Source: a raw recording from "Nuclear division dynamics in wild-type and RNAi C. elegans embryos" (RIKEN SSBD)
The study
A collection of 3D time-lapse DIC recordings of early C. elegans embryos, either wild type (N2) or with one gene silenced by RNAi, made to measure nuclear division dynamics. This file is one recording of many and was not chosen for what it shows, so it may be uneventful.

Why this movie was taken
It records one embryo after RNAi of eif-3.D (R08D7.3); the set also holds other recordings of the same RNAi and wild-type ones. Imaging is label-free DIC: there is no fluorescent marker, and contrast comes from optical differences within the embryo. The six panels are six focal planes of the same embryo, 3.5 µm apart, in reading order (left to right, top row then bottom row), so a nucleus can pass from one panel to the next. Scale 0.158 µm per pixel. 180 frames, 40 s apart, from 0 to 119.3 min of recording; time since fertilisation is not recorded, and anterior is not marked. Each frame was shrunk and divided by its median brightness, so overall brightness changes over time cannot be interpreted. 18 frames are missing from this copy and appear black; these are gaps in the file, not events in the embryo.

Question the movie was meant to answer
When and where do nuclei divide in this embryo after eif-3.D RNAi, and how do their timing and positions compare with those in wild-type embryos?

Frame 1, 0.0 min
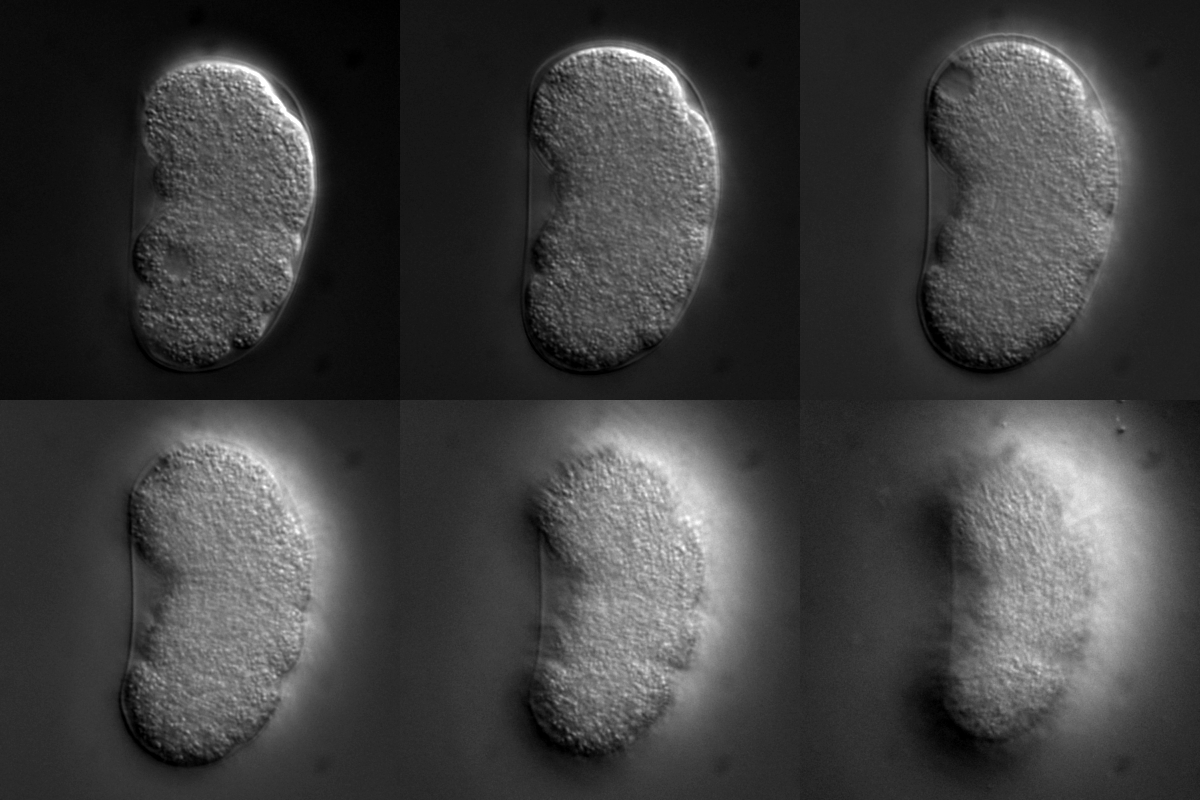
This is a single, uncleaved C. elegans zygote inside its eggshell, with its cortex actively contracting. The cytoplasm is packed with yolk and other granules; nuclei exclude them, so in label-free DIC they appear as smooth discs. Normally, sperm-derived centrosomes trigger polarity: the actomyosin cortex ruffles and flows toward the anterior, PAR proteins segregate, and the maternal and paternal pronuclei meet, centre and rotate with their centrosomes. An off-centre spindle then divides the zygote into a larger anterior AB and a smaller posterior P1, which divide asynchronously.

eif-3.D encodes a subunit of eIF3, which helps recruit ribosomes to mRNA. Early embryos depend on maternal mRNA and protein, so depletion could limit proteins needed for polarity, spindles or cell-cycle timing, although RNAi in the mother may also have affected the oocyte.

Now, the membrane pulls away from the shell in several places, with a deep indentation on one flank and smaller folds opposite, consistent with ruffling and pseudocleavage. No membrane crosses the cell. A smooth patch near one pole and another on the same flank, beyond the indentation, are probably the two pronuclei, still apart. Which is maternal, and which end is anterior, cannot yet be told.

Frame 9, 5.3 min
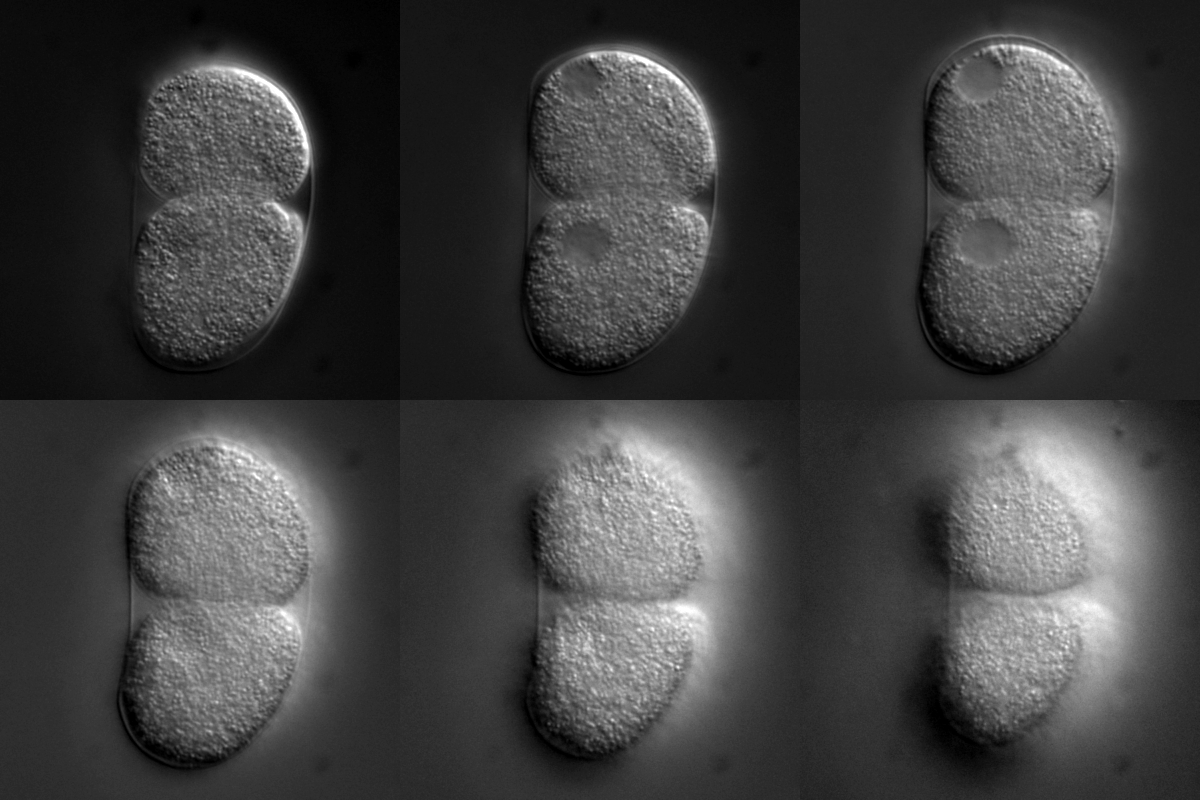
The zygote is in pseudocleavage. Its actomyosin cortex gathers scattered ruffles into one deep, ring-like constriction near mid-length, while both pronuclei enlarge. The indentation sharpens by about 2 min, a matching furrow deepens on the opposite flank, and the smaller folds smooth out, leaving two rounded lobes. This looks like a two-cell embryo, but probably isn't: both pronuclei persist as intact discs throughout, with no envelope breakdown or spindle. In wild type, such a furrow relaxes before the true first mitosis; whether this one does will test the reading.

The pronucleus beside the furrow leaves the flank, moving inward and to deeper focal planes, while the other stays close to its pole. In wild type, the sperm pronucleus starts near the posterior cortex and the maternal one migrates toward it along its microtubules, so the polar one is probably paternal and its end posterior. Nothing here clearly reveals an eIF3 defect, although the furrow is strikingly deep.

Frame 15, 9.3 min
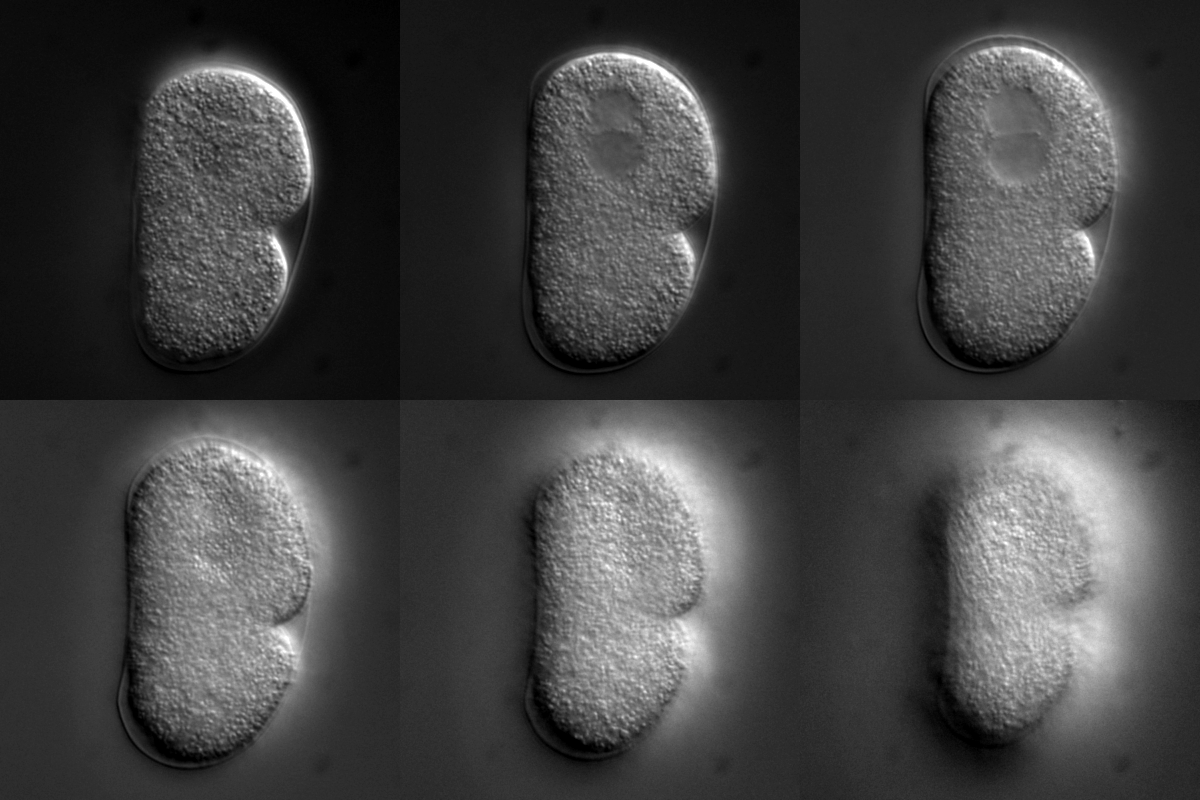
The zygote has brought its two pronuclei together, and its furrow is relaxing as a pseudocleavage furrow should. The presumed maternal pronucleus drifts inward until about 6.7 min, then speeds up, passing through the constricted neck at about 7.3 min and emerging in the other lobe by 8.0 min. That passage shows the cytoplasm was continuous across the furrow. Known wild-type migration also ends in a fast phase, with dynein pulling the pronucleus along microtubules toward the sperm centrosomes, so those asters are probably working here.

The polar pronucleus moves away from the cortex, and by 9.3 min the two press together with a flattened interface, their outlines still distinct. Meeting in this half strengthens its assignment as posterior. The cortex still holds both sides of the furrow at 8.0 min, but by 9.3 min one flank has smoothed while the other stays indented, probably from uneven loss of actomyosin tension. Pronuclear migration has thus succeeded despite the RNAi; centration and rotation are the next tests.

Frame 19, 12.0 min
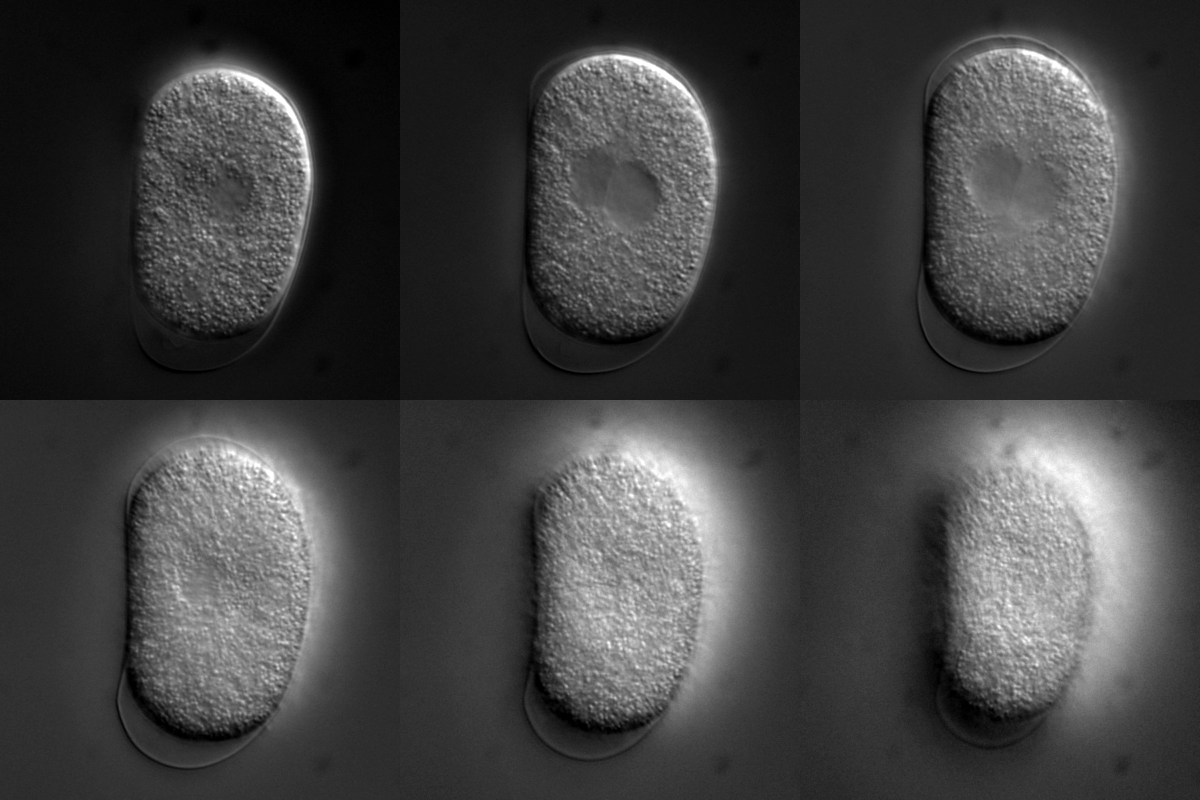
The zygote centres and rotates its joined pronuclei, placing them for the first mitosis. At 9.3 min they are stacked along the long axis near the presumed posterior pole; by 10.0 min their interface tilts and they have edged inward. By 12.0 min they lie side by side close to mid-length, with the interface turned nearly parallel to the long axis. In wild type, the centrosomes sit at opposite ends of this interface, and dynein pulling on their microtubules drives both movements. The centrosomes here have therefore probably aligned with the long axis, although they are not clearly resolved. Missing frames after 10.0 min hide the speed of the turn.

The cortex lets the remaining furrow go, leaving a smooth oval cell without a dividing membrane, which confirms pseudocleavage. The cell also shortens and withdraws from the shell at the presumed anterior pole, probably as cortical tension rounds it. Both pronuclei remain distinct, so envelope breakdown is still ahead; eIF3 RNAi has not blocked centration or rotation.

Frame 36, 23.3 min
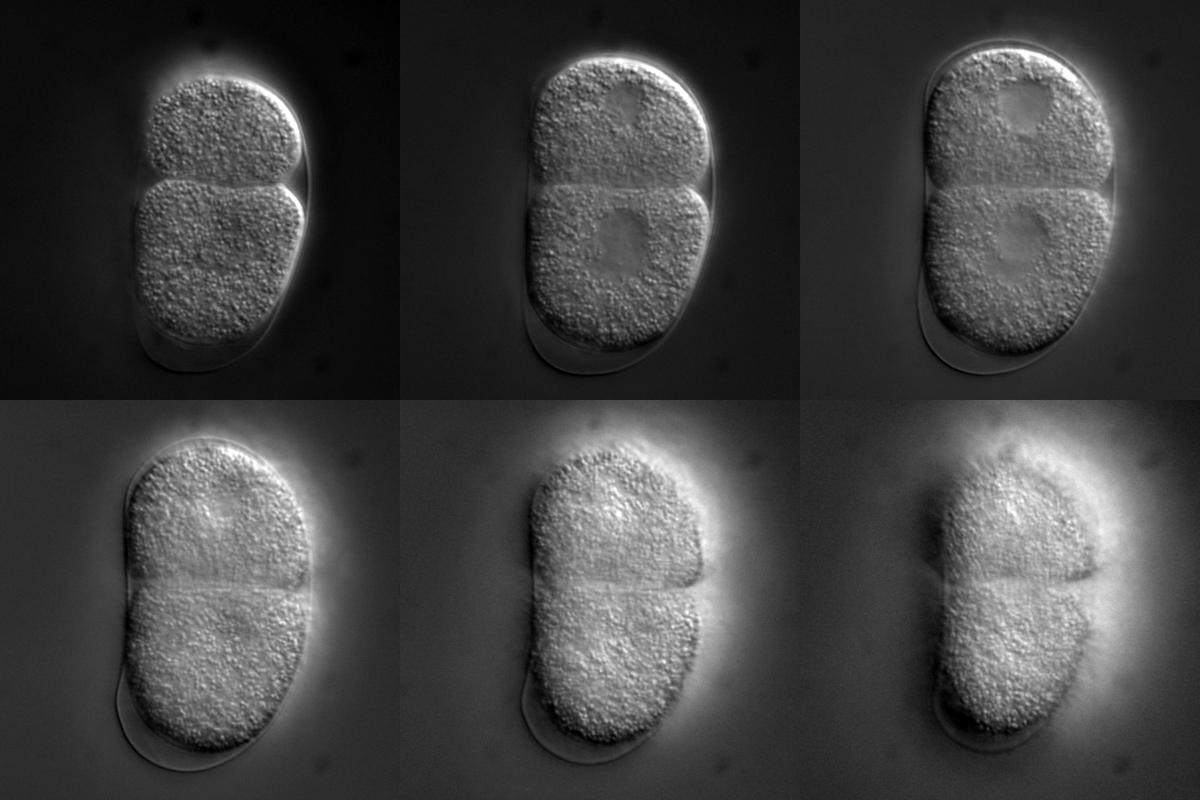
The zygote completes its first mitosis and asymmetric cytokinesis, producing two daughters with rebuilt nuclei. By 14.0 min the pronuclei have lost their separate outlines, leaving a smaller clear area, consistent with envelope breakdown. At 17.3 min a narrow, granule-poor zone stretches along the long axis, probably the elongating anaphase spindle, with microtubules excluding yolk; chromosomes cannot be resolved. This orientation fits the inferred rotation.

The cortex forms a furrow across the cell by 19.3 min, indented more sharply on one flank. Unlike the pseudocleavage furrow, it persists as a cell boundary in every plane. It lies off-centre, making the presumed posterior cell smaller: probably P1, with the larger AB opposite. In wild type, stronger posterior pulling displaces the spindle this way, so functional polarity is likely here.

By 23.3 min both cells hold nuclei, AB's central and P1's nearer its outer pole. eIF3 RNAi has not prevented this division; the AB–P1 delay comes next.

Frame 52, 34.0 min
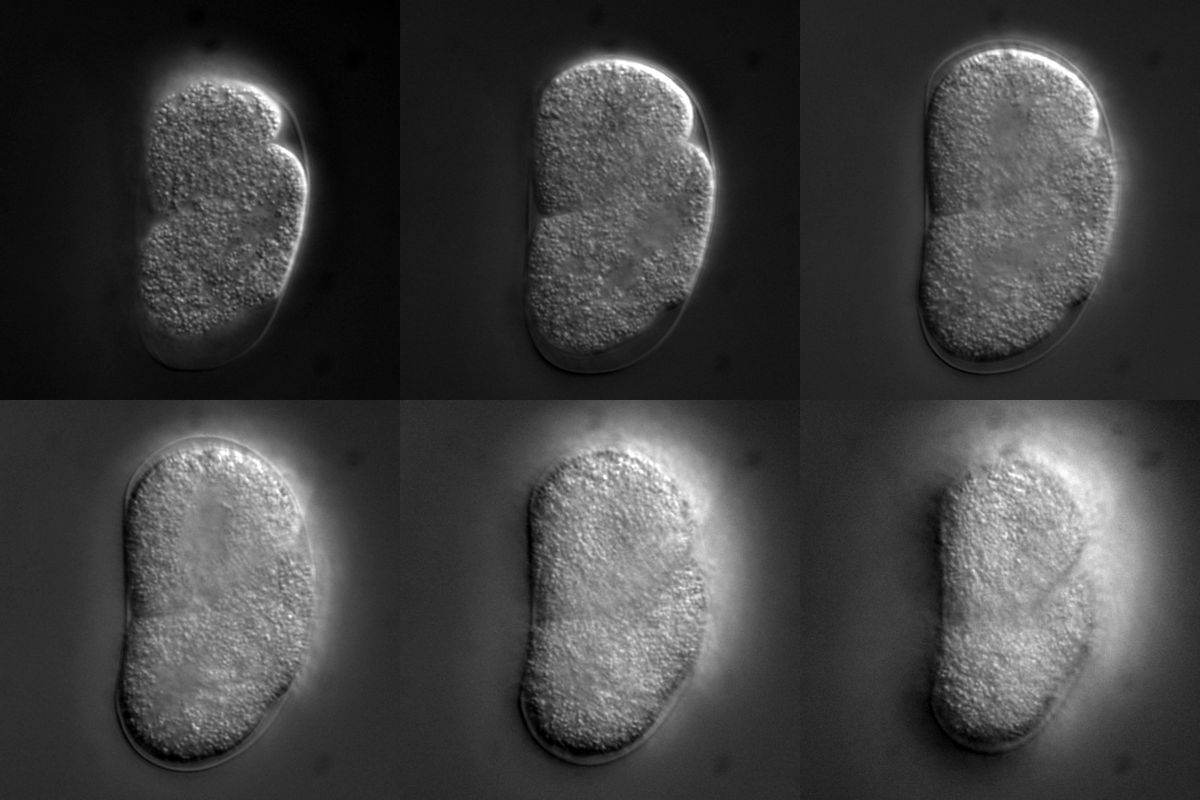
AB has entered mitosis ahead of P1, so the embryo shows the normal order of asynchrony. Both nuclei rebuild as rounded discs by 26.7 min, then AB's becomes indistinct at 30.7–32.0 min, consistent with envelope breakdown, while P1's is still round. By 34.0 min AB has two smooth areas along an oblique line, one near the flank beside P1 and one farther toward the anterior. They are probably the separated spindle poles or chromosome sets in anaphase, but AB has no completed furrow.

AB first bulges into P1 by 28.7 min, probably from greater cortical tension as it rounds. Between 32.0 and 34.0 min it lengthens, slides along one flank and fills much of the anterior gap. Wild-type AB spindles also skew as they elongate within the shell. P1's nucleus moves to deeper planes, and by 34.0 min its clear area is more central, stretched along the long axis and indistinct, suggesting mitotic entry. eIF3 RNAi has not abolished AB–P1 asynchrony; whether the timing is altered needs wild-type comparison.

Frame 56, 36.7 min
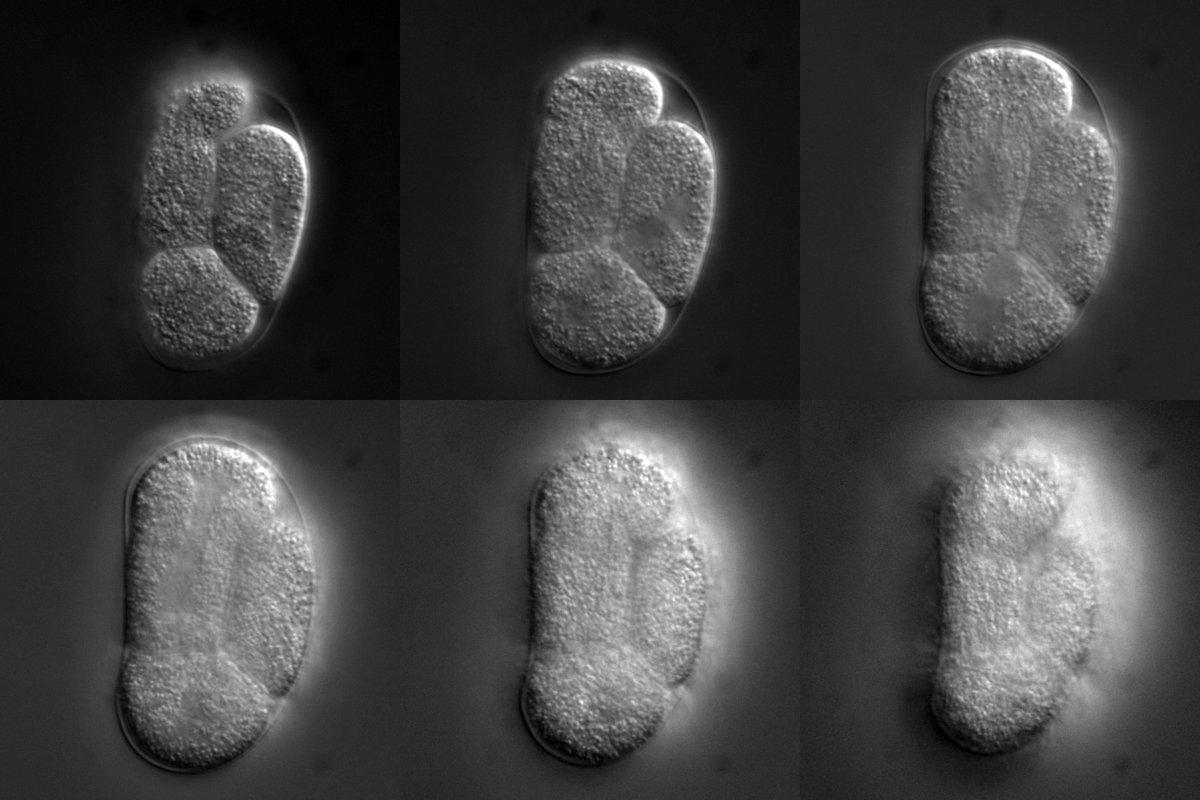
AB completes its visible cleavage while P1's spindle elongates, taking the embryo to three cells on the way to four. AB's furrow cuts in from the outer flank at 34.7 min, and by 36.0 min a membrane separates its daughters in the sharpest planes. This supports the earlier anaphase reading. The presumed anterior daughter is probably ABa. Its sister, probably ABp, lies along P1's flank and is pushed slightly toward the posterior. In wild type, this skew helps set the dorsal–ventral axis, with ABp dorsal.

Both daughters contain a smooth area by 36.7 min, probably nuclei re-forming, but neither yet has a sharp outline. P1 lengthens against ABa, and its border with ABp turns from oblique to nearly parallel with the long axis. Inside P1, a granule-poor streak widens near its anterior end, consistent with anaphase along the long axis, the orientation expected for EMS and P2. P1 has no clear boundary across it, so it trails AB by at least two minutes. Division order and spindle orientation look normal despite eIF3 RNAi.

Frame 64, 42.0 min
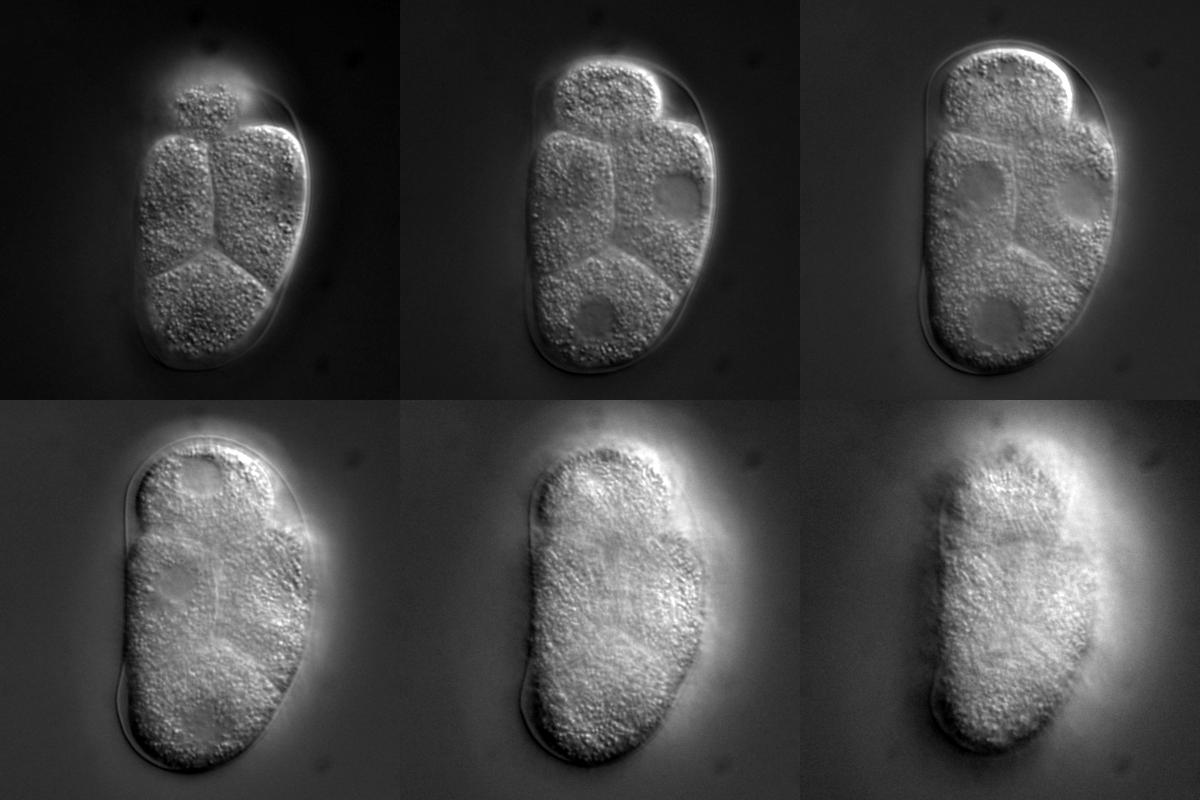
P1 completes cytokinesis, producing a four-cell embryo in which P2 is smaller than EMS. The cleavage completes quickly: P1 is only slightly waisted at 36.7 min, yet by 37.3 min a transverse boundary sets P2 apart at the posterior pole. AB began furrowing at 34.7 min, so P1 trails it by roughly 2–3 min. The unequal cut suggests that PAR-dependent polarity still displaces P1's spindle.

The nuclei of ABa and ABp reappear first, distinct by about 38.7 min. Those of EMS and then P2 become clearer by 40.0–42.0 min and keep enlarging, as nuclear import refills them. ABa's and ABp's nuclei also move apart, probably carried by their centrosomes.

The cells settle into a diamond: EMS and ABp press together, wedging against ABa and separating it from P2. Wild-type P2 uses its contacts to signal to EMS by Wnt and to ABp by Notch. DIC cannot show whether eIF3 depletion impairs that signalling, but the geometry supports the earlier identities.

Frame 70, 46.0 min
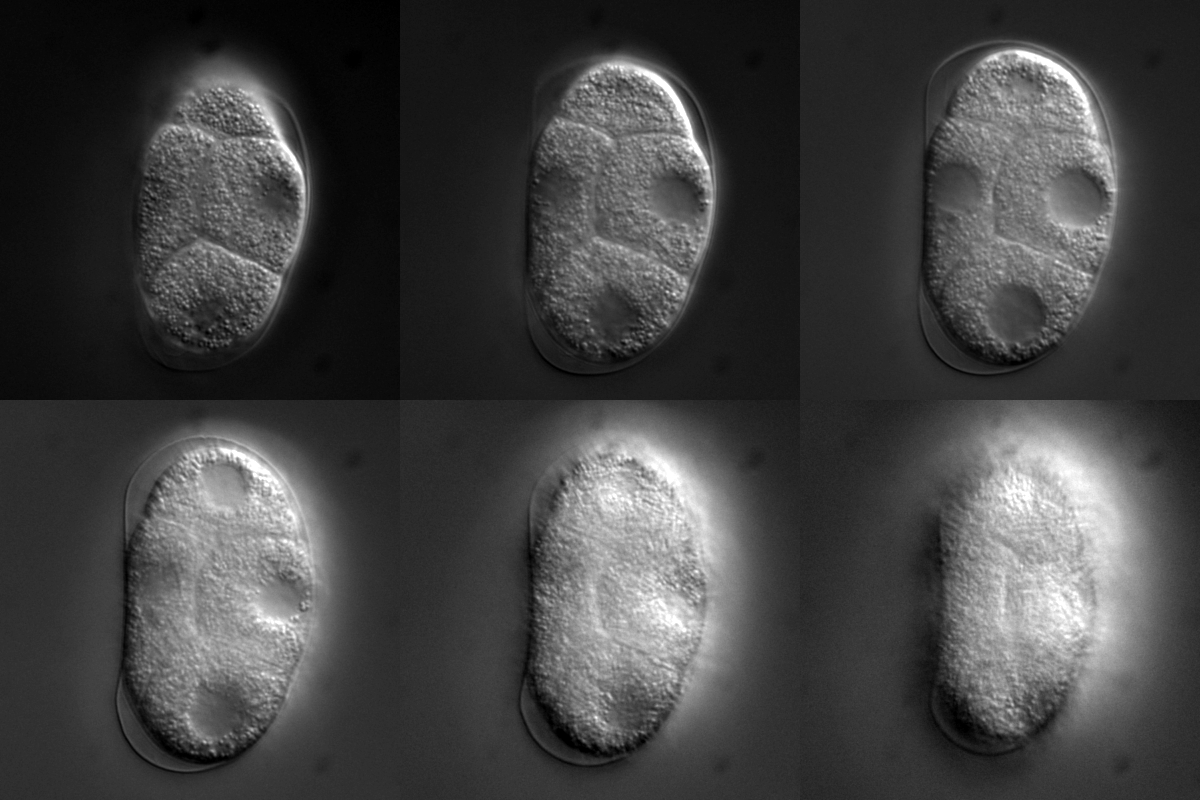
The four-cell embryo is in interphase and drawing itself into a more compact shape. P2 begins as a rounded cell set apart from its neighbour by a deep notch; by 46.0 min the notch is nearly filled as P2 spreads against the presumed ABp. This probably reflects falling cortical tension after cytokinesis, letting adhesion widen the contact. In wild type, P2's Notch ligand signals to ABp here, though DIC cannot show whether it does so in this embryo. ABp also broadens, pushing the EMS border sideways, and ABa pulls away from the anterior shell.

All four nuclei stay intact, and those of ABa and ABp become large, sharply outlined discs, consistent with continued import and DNA replication before mitosis. ABp's nucleus lies close to its outer cortex, the presumed EMS nucleus shifts outward, and P2's moves toward the ABp side, probably carried with its centrosomes and the changing cell shape. No envelope breaks down, so growth and adhesion continue despite eif-3.D RNAi; the next timing test is entry into mitosis by ABa and ABp.

